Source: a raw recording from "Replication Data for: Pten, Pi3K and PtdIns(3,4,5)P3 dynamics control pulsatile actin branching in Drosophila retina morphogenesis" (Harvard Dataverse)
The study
The authors film live Drosophila retinas (pupal, inferred; exact age not recorded) by confocal microscopy, comparing wild-type eyes with eyes altered for Pten, Pi3K or Rac, using reporters of junctions, F-actin, myosin II, Abi, PIP3, Rac1, Pi3K and Pten. Pi3K makes the lipid PIP3 and Pten removes it.

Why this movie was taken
It is one of the wild-type recordings, made to follow Pi3K together with F-actin. Green: ubi-Pi3K21B::GFP, the Pi3K regulatory subunit. Magenta: GMR-driven Lifeact::Ruby, F-actin. Overlap is white; channel identity is inferred. Single face-on view of ommatidia, each with four cone cells inside two primary pigment cells, surrounded by lattice cells and bristles. 60 frames, one per minute, 0 to 59 min (frames 1-60 of the acquisition); 0.133 µm per pixel, field about 101 µm wide. No stimulus is recorded. Stacks were z-aligned, smoothed and projected, then downscaled with fixed contrast, so depth is lost and events under a minute are missed. The eye is curved and the slab thin: dark areas, changes in visible area or fading can reflect focus drift or bleaching. It was not chosen for what it shows and may be uneventful.

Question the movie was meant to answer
Where are the Pi3K subunit and F-actin found in the wild-type retina, and does either distribution change over the hour?

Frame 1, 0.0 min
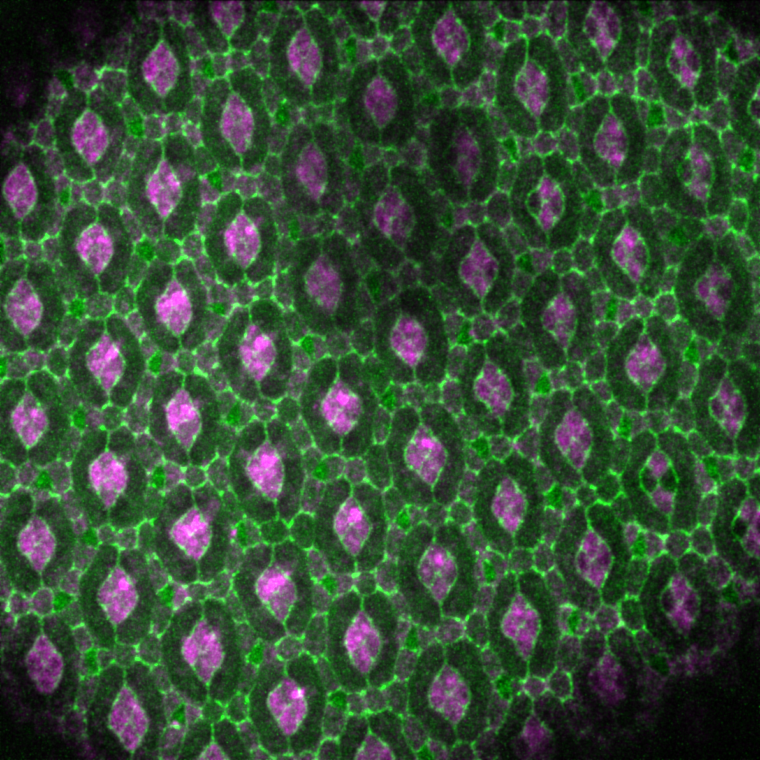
This is the epithelium of the fly retina, seen at its apical face. In each ommatidium, four cone cells sit inside two large primary pigment cells, and shared lattice cells and bristle groups complete the hexagonal array. The arrangement is already well established, with paired primaries around every cone cluster and narrow lattice cells between units, so any remodelling now should mostly adjust contacts.

Pi3K21B is the regulatory subunit that, in other work, brings the catalytic subunit to membranes, where it makes PIP3; PIP3 can promote Rac-driven branched actin, and Pten opposes it. In other studies of this tissue, lattice contacts lengthen and shorten as their actomyosin oscillates [PMC12848579]. The movie asks whether Pi3K and F-actin shift during such behaviour.

Here Pi3K21B lines cell contacts, most strongly and unevenly around lattice cells, with brighter spots at many vertices. Compact bristle-group cells hold it throughout their cytoplasm but show almost no Lifeact, probably because the GMR driver is weak in them; the primaries' interiors hold little of either. Lifeact is strongest inside the cone outlines and weaker over lattice cells. Because depth is projected, that central signal may combine cone apices with photoreceptor actin just beneath. The dimmer ommatidia toward the upper centre probably lie off the focal plane. Subunit location alone does not report Pi3K activity.

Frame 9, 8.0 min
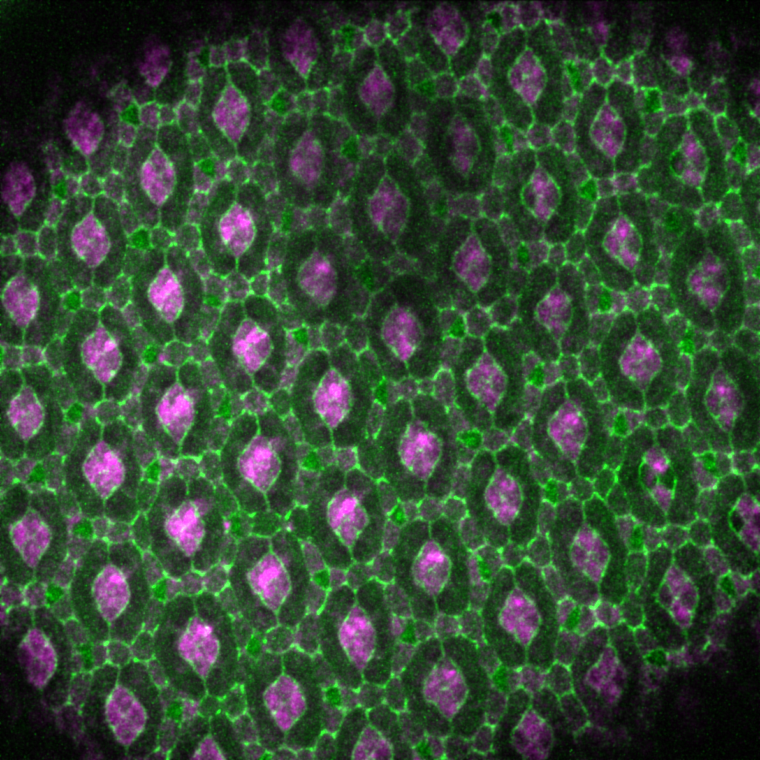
Lattice contacts are remodelling gently while the retina keeps its architecture. Contacts about 2 µm long typically lengthen and shorten by some 0.7 µm within these eight minutes, and I see no clear cell exchange. Pi3K21B stays on the same classes of contact, but its level at each lattice vertex or edge rises and falls over a few minutes. F-actin at the same spot tends to change with it (mean correlation about 0.2), whereas F-actin at the next spot, 2-3 µm away, hardly does. That fits local pulses of cortex assembly, although crowded membrane could brighten both reporters. There is no tissue-wide gain or loss.

Bright Lifeact patches inside the cone clusters shift between frames while the cone outlines hold their shape. Cone-cell actin turnover or a slightly different sampled depth could produce this. One compact Lifeact spot beside a bristle group persists; the bristle cells themselves are Lifeact-poor, so it probably belongs to an adjoining lattice cell.

Ommatidia at the upper-left margin lose their Pi3K-lined contacts but keep cone-cell Lifeact, while some at the lower right gain outlines. This fits tissue drift across a curved eye, and suggests cone F-actin extends beyond the junctional plane.

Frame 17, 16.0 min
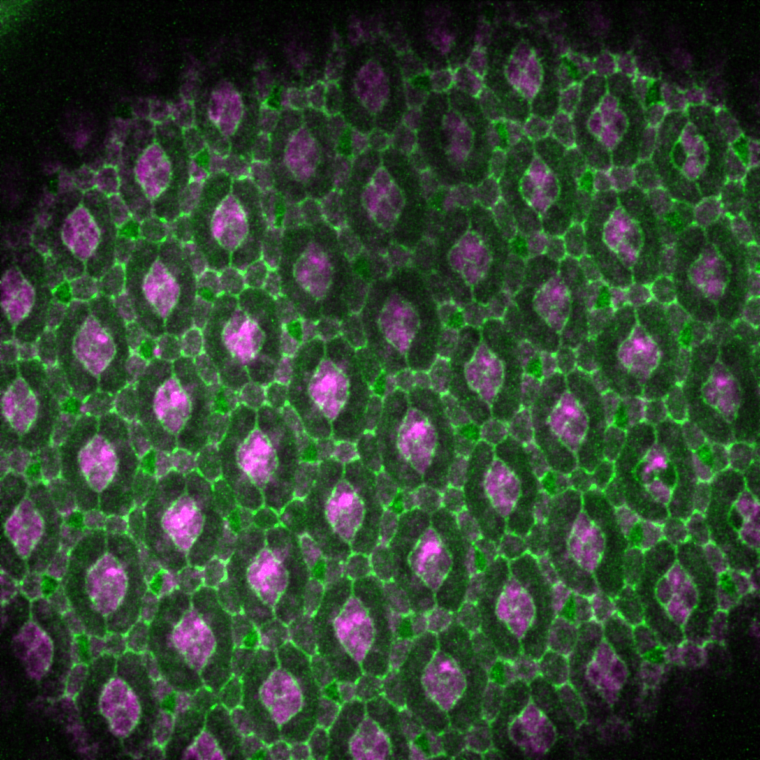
Lattice contacts go on fluctuating without lasting rearrangement. They lengthen and shorten by roughly 0.7 µm, I can see no lasting neighbour exchange, and Pi3K21B rises and falls locally by about a quarter from trough to peak. F-actin at the same contact or vertex tends to follow suit, with no such match to the next site along, so the two share local pulses even though the tissue-wide level of Pi3K21B is steady.

In several clusters toward the left, concentrated Lifeact patches give way to a more even, dimmer mesh after about 12 min, while clusters farther from the margin keep bright patches. Patches are now clearly stronger toward the middle of the visible dome, which is cut deepest. Much of the loss is therefore probably drift; the outermost cones' Lifeact fades too, after their Pi3K outlines.

A few ommatidia near the right margin contain cone cells with little Lifeact beside well-labelled ones, as expected if the driver is uneven in cone cells [PMC12848579]. In one of them, a bright patch brightens and by 13-16 min reaches toward one Lifeact-poor cell, while the opposite cell stays dark.

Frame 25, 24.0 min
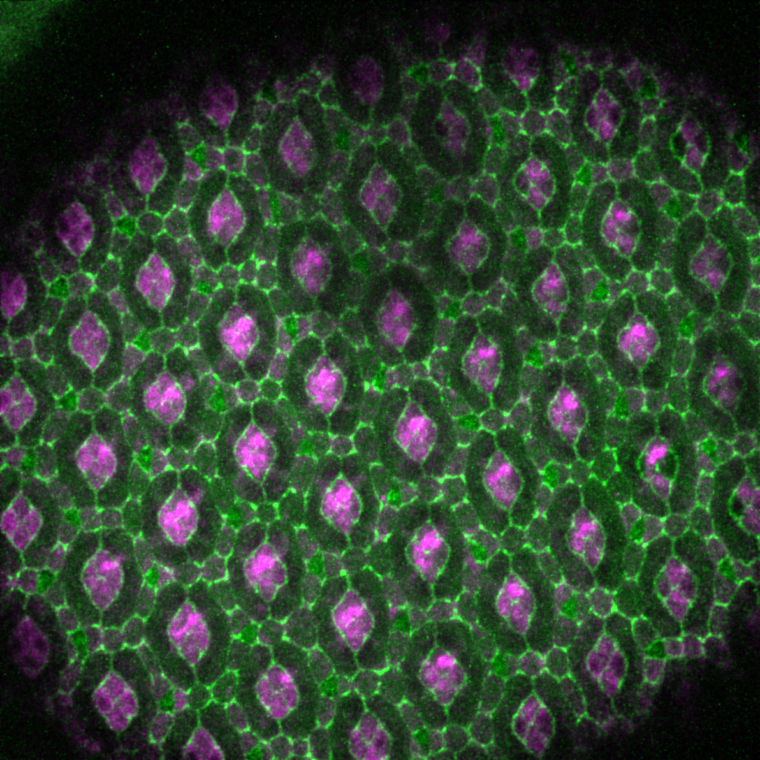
Bright Lifeact patches strengthen in many ommatidia right of centre, and these probably lie beneath the cone apices. Several patches roughly double between 16 and 24 min, and about four in five sit toward the same primary-primary seam, a bias already present earlier. One ommatidium near the right margin is telling. Two of its cone cells are Lifeact-poor, yet by 21-24 min an oblique bright bar runs across the cone boundaries into one of them. A structure ignoring those boundaries is unlikely to be one cone cell's apical cortex. Photoreceptor apical actin, seen through a tilted ommatidium, is my best guess, since this driver labels photoreceptors in other work [PMC12848579]. Actin assembly cannot be excluded.

Pi3K21B does not gather at these patches. At lattice contacts, however, it continues to pulse together with local F-actin. At one vertex toward the upper left, where four contacts converge, it rises by about half by 22 min. Lattice cells show no clear neighbour exchange.

Upper-left margin ommatidia lose more Pi3K outlines and then cone Lifeact, again fitting drift.

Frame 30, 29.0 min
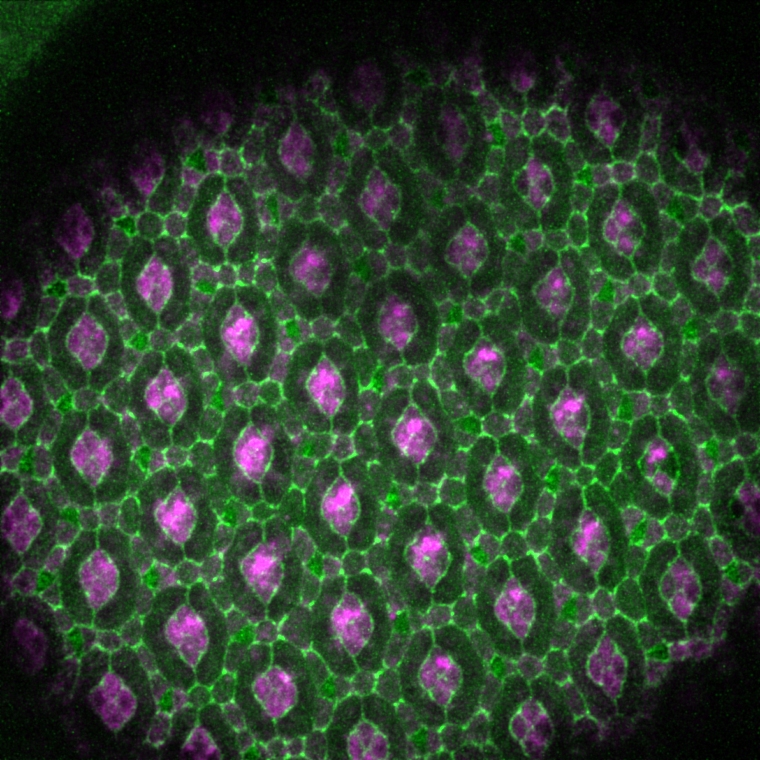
The retina is still remodelling at its lattice contacts, while the deep Lifeact patches keep their shared lean. About four patches in five still sit toward the same primary-primary seam, as at 24 min. A few lose a concentrated patch, notably toward the lower edge and the right, and one cluster toward the left gains a more compact one. Strong patches remain commonest away from the rim of the visible dome, so depth and tilt explain most of this divergence; local actin turnover may add to it.

Pi3K21B shows no matching change at the cone clusters. In the lattice it pulses for about three minutes at a time, and over the first half hour F-actin at the same contact rises with it or slightly before it. The lead is under a minute, so scan order could contribute.

One lattice cell toward the upper left trades contact between two neighbours: from 24 to 29 min one edge shortens by roughly 2 µm as the adjoining edge grows. I cannot confirm a completed exchange, because that region is also leaving the plane.

Cone Lifeact keeps fading along the upper-left margin, and an upper-right ommatidium now loses its cone outline, which fits continuing drift rather than biological loss.

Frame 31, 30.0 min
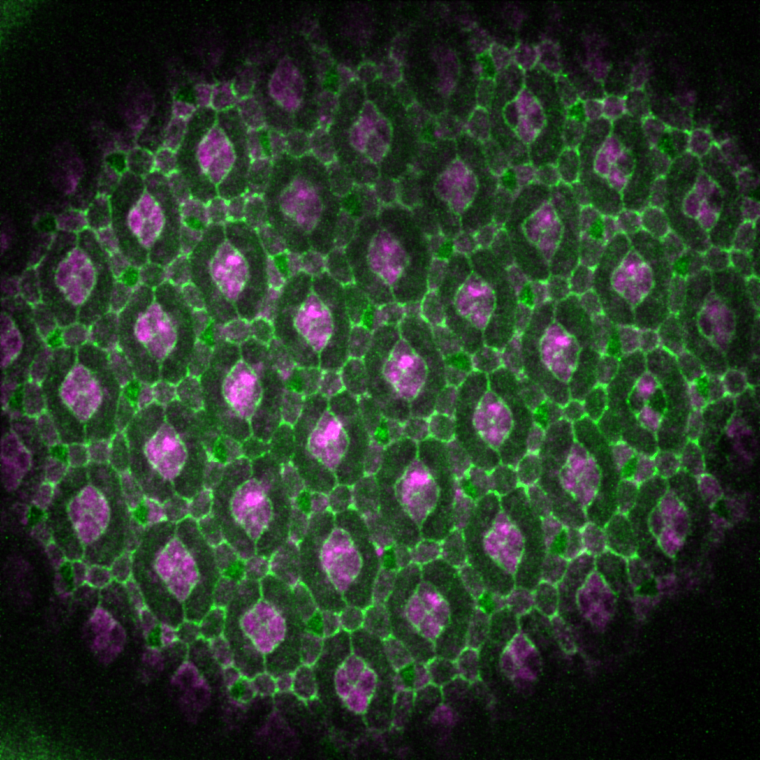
The retina moves as one sheet by about 8.7 µm within this minute. Cone clusters, primaries, lattice cells and bristle groups keep their spacing and neighbours, so this is probably whole-eye movement or stage recentring, not cell migration. Peripheral ommatidia along the lower and left edges lose Pi3K outlines and much of their cone Lifeact, and the upper edge also fades, so the focal plane has probably shifted over the dome too.

Most Lifeact patches travel with their ommatidia and still sit near the same primary-primary seam, which argues against a pattern fixed by illumination. Within the same minute, though, patches weaken in several right-hand and lower clusters and strengthen in a few toward the middle and left. In the ommatidium with two Lifeact-poor cone cells, the bright bar shrinks abruptly and leaves the poor cell dark again. So sudden a change alongside the movement favours a structure sampled at a different depth over actin turnover.

Pi3K21B stays on lattice contacts, vertices and cone outlines and in bristle-group cytoplasm. A compact Lifeact spot beside one lower bristle group is bright now; it is not the one seen there-abouts early on, so such spots come and go.

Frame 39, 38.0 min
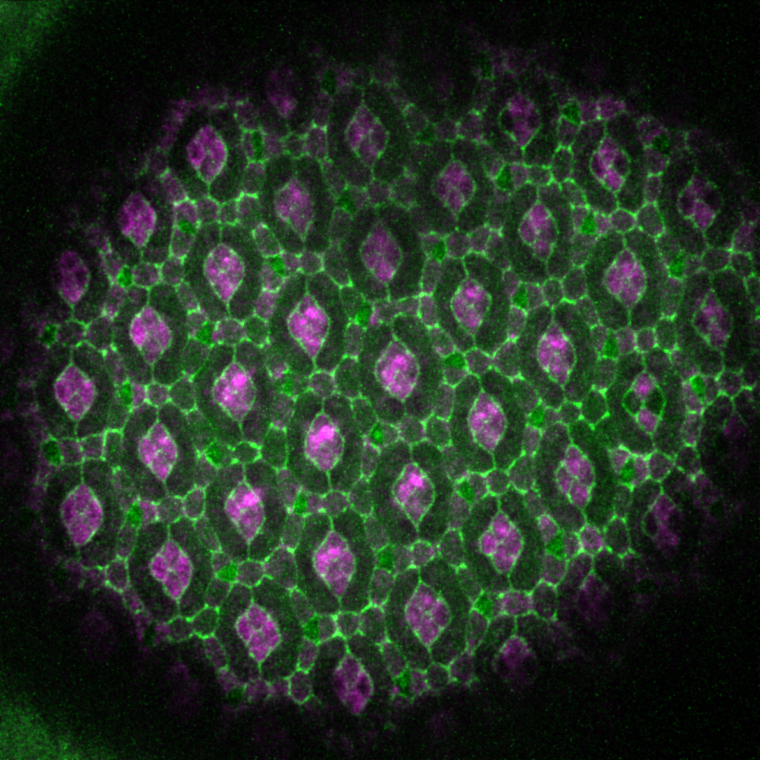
The lattice keeps pulsing while the sampled depth goes on changing. Contacts lengthen and shorten by about 0.7 µm with no clear neighbour exchange. Pi3K21B rises and falls on individual edges and vertices, still in step with F-actin at the same place (mean correlation about 0.25) and not with the next site along, and without lasting enrichment.

Toward the left, one cluster's compact Lifeact patch breaks up by about 34 min and its four cells become more even. Its neighbour toward the centre keeps a strong patch, increasingly confined to one side of the group, as do several others near the middle. Good Pi3K outlines do not fix the depth below the junctions, and patches survive best where the dome is cut deepest. The divergence is therefore what outward drift would give, though local turnover may contribute. Cone contacts stay labelled by Pi3K21B whether or not a patch lies inside.

Left and lower margin ommatidia lose Pi3K outlines before Lifeact, while several upper-centre ommatidia gain sharper cone outlines and primary-primary seams. That supports the earlier view that the latter were off-plane, and means these gains are probably not Pi3K recruitment.

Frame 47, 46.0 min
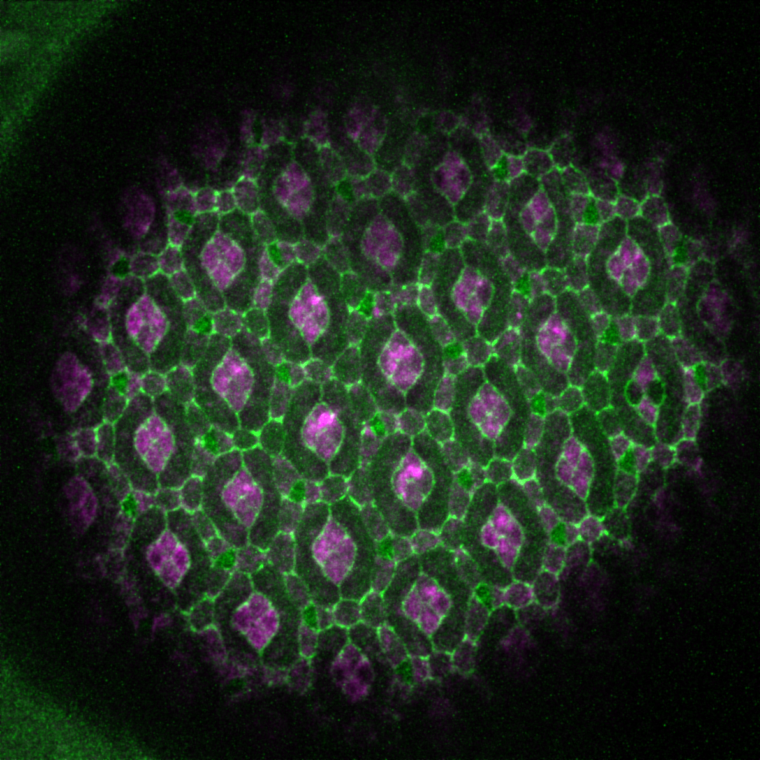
Lifeact patches fade inside many cone clusters, in the order expected if the imaged slab is moving outward over the dome. In the left-centre ommatidia, two clusters lose their bright patches by about 41-43 min and a third becomes more even by 43 min, while all stay well outlined. Two neighbours nearer the centre, cut deeper, keep compact patches on one side of the group. On a curved eye, neighbours should not dim together, so this asynchrony is not evidence for local disassembly, although some turnover remains possible.

Pi3K21B stays on cone outlines and lattice contacts whether patches vanish or persist. Lattice vertices still pulse with it. One small lattice cell between left-centre ommatidia keeps an apical area near 8 µm² from 42 to 46 min, while Pi3K21B thickens at its vertices around 45-46 min. Recruitment or crowded membrane at the vertices could explain that without contraction of the whole cell. F-actin elsewhere in the lattice continues to rise and fall with the subunit at the same sites.

Left and upper margin ommatidia keep leaving the junctional plane, while the Lifeact-poor cone cells near the right margin are poor at this level.

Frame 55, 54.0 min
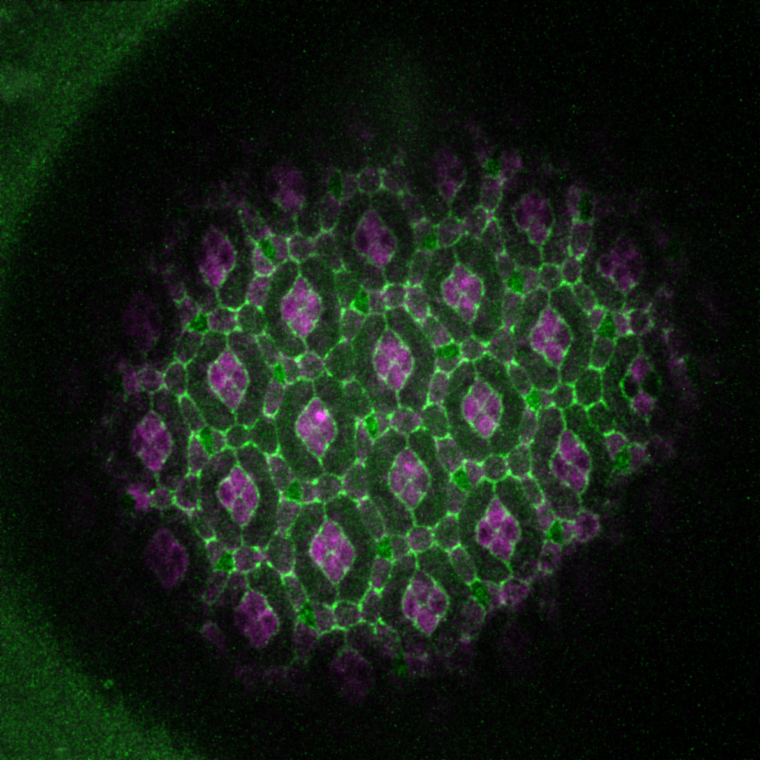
The slab now samples a shallower and smaller cap of the retina, and the Lifeact patches fade accordingly. Ommatidia around most of the margin lose Pi3K outlines, then Lifeact, as the cap's radius falls from about 42 to 35 µm. One left-centre cluster loses its small patch by about 51 min. Nearer the centre, one of the two clusters that had kept strong patches shrinks its patch to a spot and becomes nearly even by 53-54 min, while the other retains a smaller, compact spot. Good outlines in all three do not rule out a depth change, because the outlines span the junctions and the patches probably lie below them. Disassembly of actin is therefore not needed to explain the loss.

Pi3K21B remains on cone outlines, lattice contacts and vertices as the patches fade. Individual lattice sites still brighten and dim within minutes, with a weaker but similar match to local F-actin. The small lattice cell between left-centre ommatidia stays open at about 8 µm² until at least 51 min. I see no clear neighbour exchange.

If the slab is moving outward, the cone Lifeact that outlasts the outlines at the margin lies apical to the junctions.

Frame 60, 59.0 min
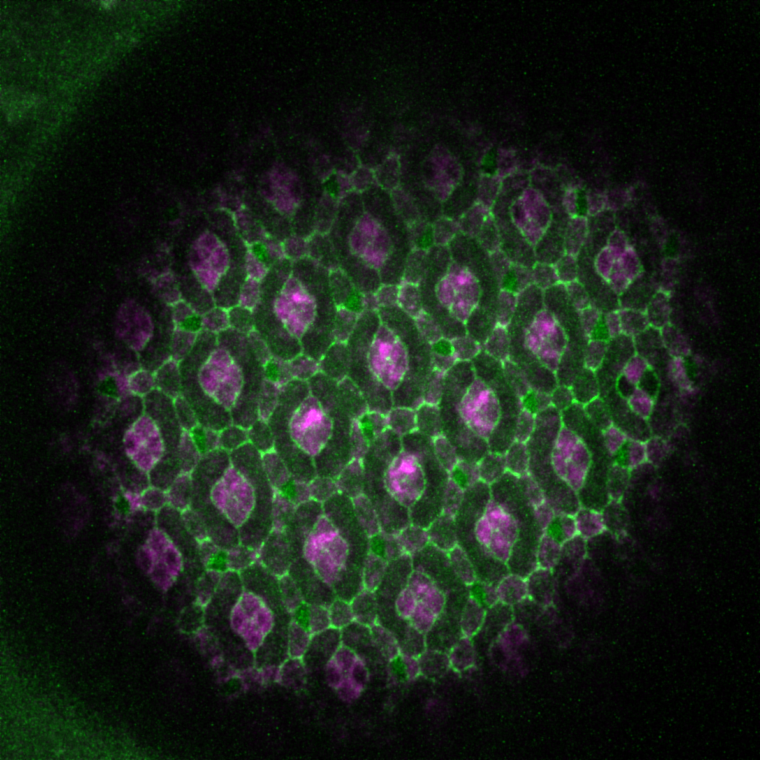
The retina has most likely been refocused deeper between 55 and 56 min rather than reorganised. In that one step, margin ommatidia all round regain Lifeact and Pi3K outlines, the visible cap widens from about 35 to 40 µm in radius, and several central cone clusters show strong Lifeact patches, most near the same primary-primary seam. On a dome, a plane moved inward samples the centre deepest, so these patches probably sit below the level seen just before, with the paler cone meshwork above. Some are oblique bars crossing cone-cell boundaries, which suits photoreceptor apical actin under the cones better than a store inside one cone cell. That identity is a guess, and simultaneous actin assembly is possible but less likely. From 56 to 59 min the patches persist and change shape modestly.

Pi3K21B stays on cone outlines, lattice contacts and vertices and in bristle-group cytoplasm, without gathering at the patches. Over the hour I see no sustained redistribution of the subunit, but at lattice contacts it pulses for minutes together with local F-actin. Apart from one possible trade of contacts near 24-29 min, lattice neighbours held. Neither reporter measures Pi3K activity.

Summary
The retinal epithelium held its architecture for the hour while its lattice contacts kept fluctuating. Four cone cells stayed inside paired primaries. Lattice contacts about 2 µm long lengthened and shortened by some 0.7 µm over minutes; one lattice cell traded contact between two neighbours at 24-29 min, but I could not confirm an exchange. Pi3K21B, which in other work brings the Pi3K catalytic subunit to membranes, stayed on contacts and in bristle-group cytoplasm, and pulsed locally with F-actin at lattice sites. Bright Lifeact patches inside the cone outlines leaned toward the same primary-primary seam throughout. They strengthened right of centre by 24 min, faded from the margin inward after 30 min, and returned in one step at 55-56 min. That pattern fits drift over a dome, then a refocus, on a structure below the junctions. The sheet shifted about 8.7 µm at 30 min, probably as whole-eye movement or recentring.

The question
The movie answers location well and change partly. Pi3K21B lines lattice contacts, with bright vertices, and also primary and cone outlines; it fills bristle-group cells, which lack Lifeact (0 and 30 min). F-actin is strongest inside cone outlines and weaker in lattice cells, though GMR expression differs between cells. Neither shows a sustained redistribution. At lattice contacts and vertices, Pi3K21B rises in pulses of about three minutes, typically by a tenth or so. F-actin at the same site rises with it or up to a minute before (correlation about 0.35, against almost none at the next site); a second wild-type eye gives the same result. Pi3K21B does not gather at the patches inside cone clusters (30, 46 and 59 min). Crowded membrane could raise both lattice signals, scan order could affect the small lead, and neither reporter measures Pi3K activity.

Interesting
First, Pi3K21B and F-actin pulse together at single lattice contacts, with no match 2-3 µm away. This could mark local bursts of branched actin, with Pi3K arriving during or just after assembly. I am confident in the co-fluctuation and less so in the order. Faster imaging with a membrane marker, a PIP3 sensor and an Abi reporter, then acute Pi3K inhibition, would test it.

Second, the seam-side patches probably lie beneath the cone apices. In one ommatidium near the right margin, a bright bar crossed into a Lifeact-poor cone cell at 21-24 min and largely vanished with the 30 min shift. Photoreceptor apical actin seen through tilted ommatidia is likely, since this driver labels photoreceptor rhabdomeres in other work [PMC12848579]; a deeper cone-cell structure is possible. Full-depth stacks with photoreceptor and cone markers would decide.

Third, that ommatidium has two opposite cone cells poor in Lifeact though Pi3K21B outlines them. Uneven driver expression is likely, as reported for this driver in cone cells [PMC12848579]; a true actin difference is possible. Phalloidin staining, with a ubiquitous Lifeact, would distinguish these.

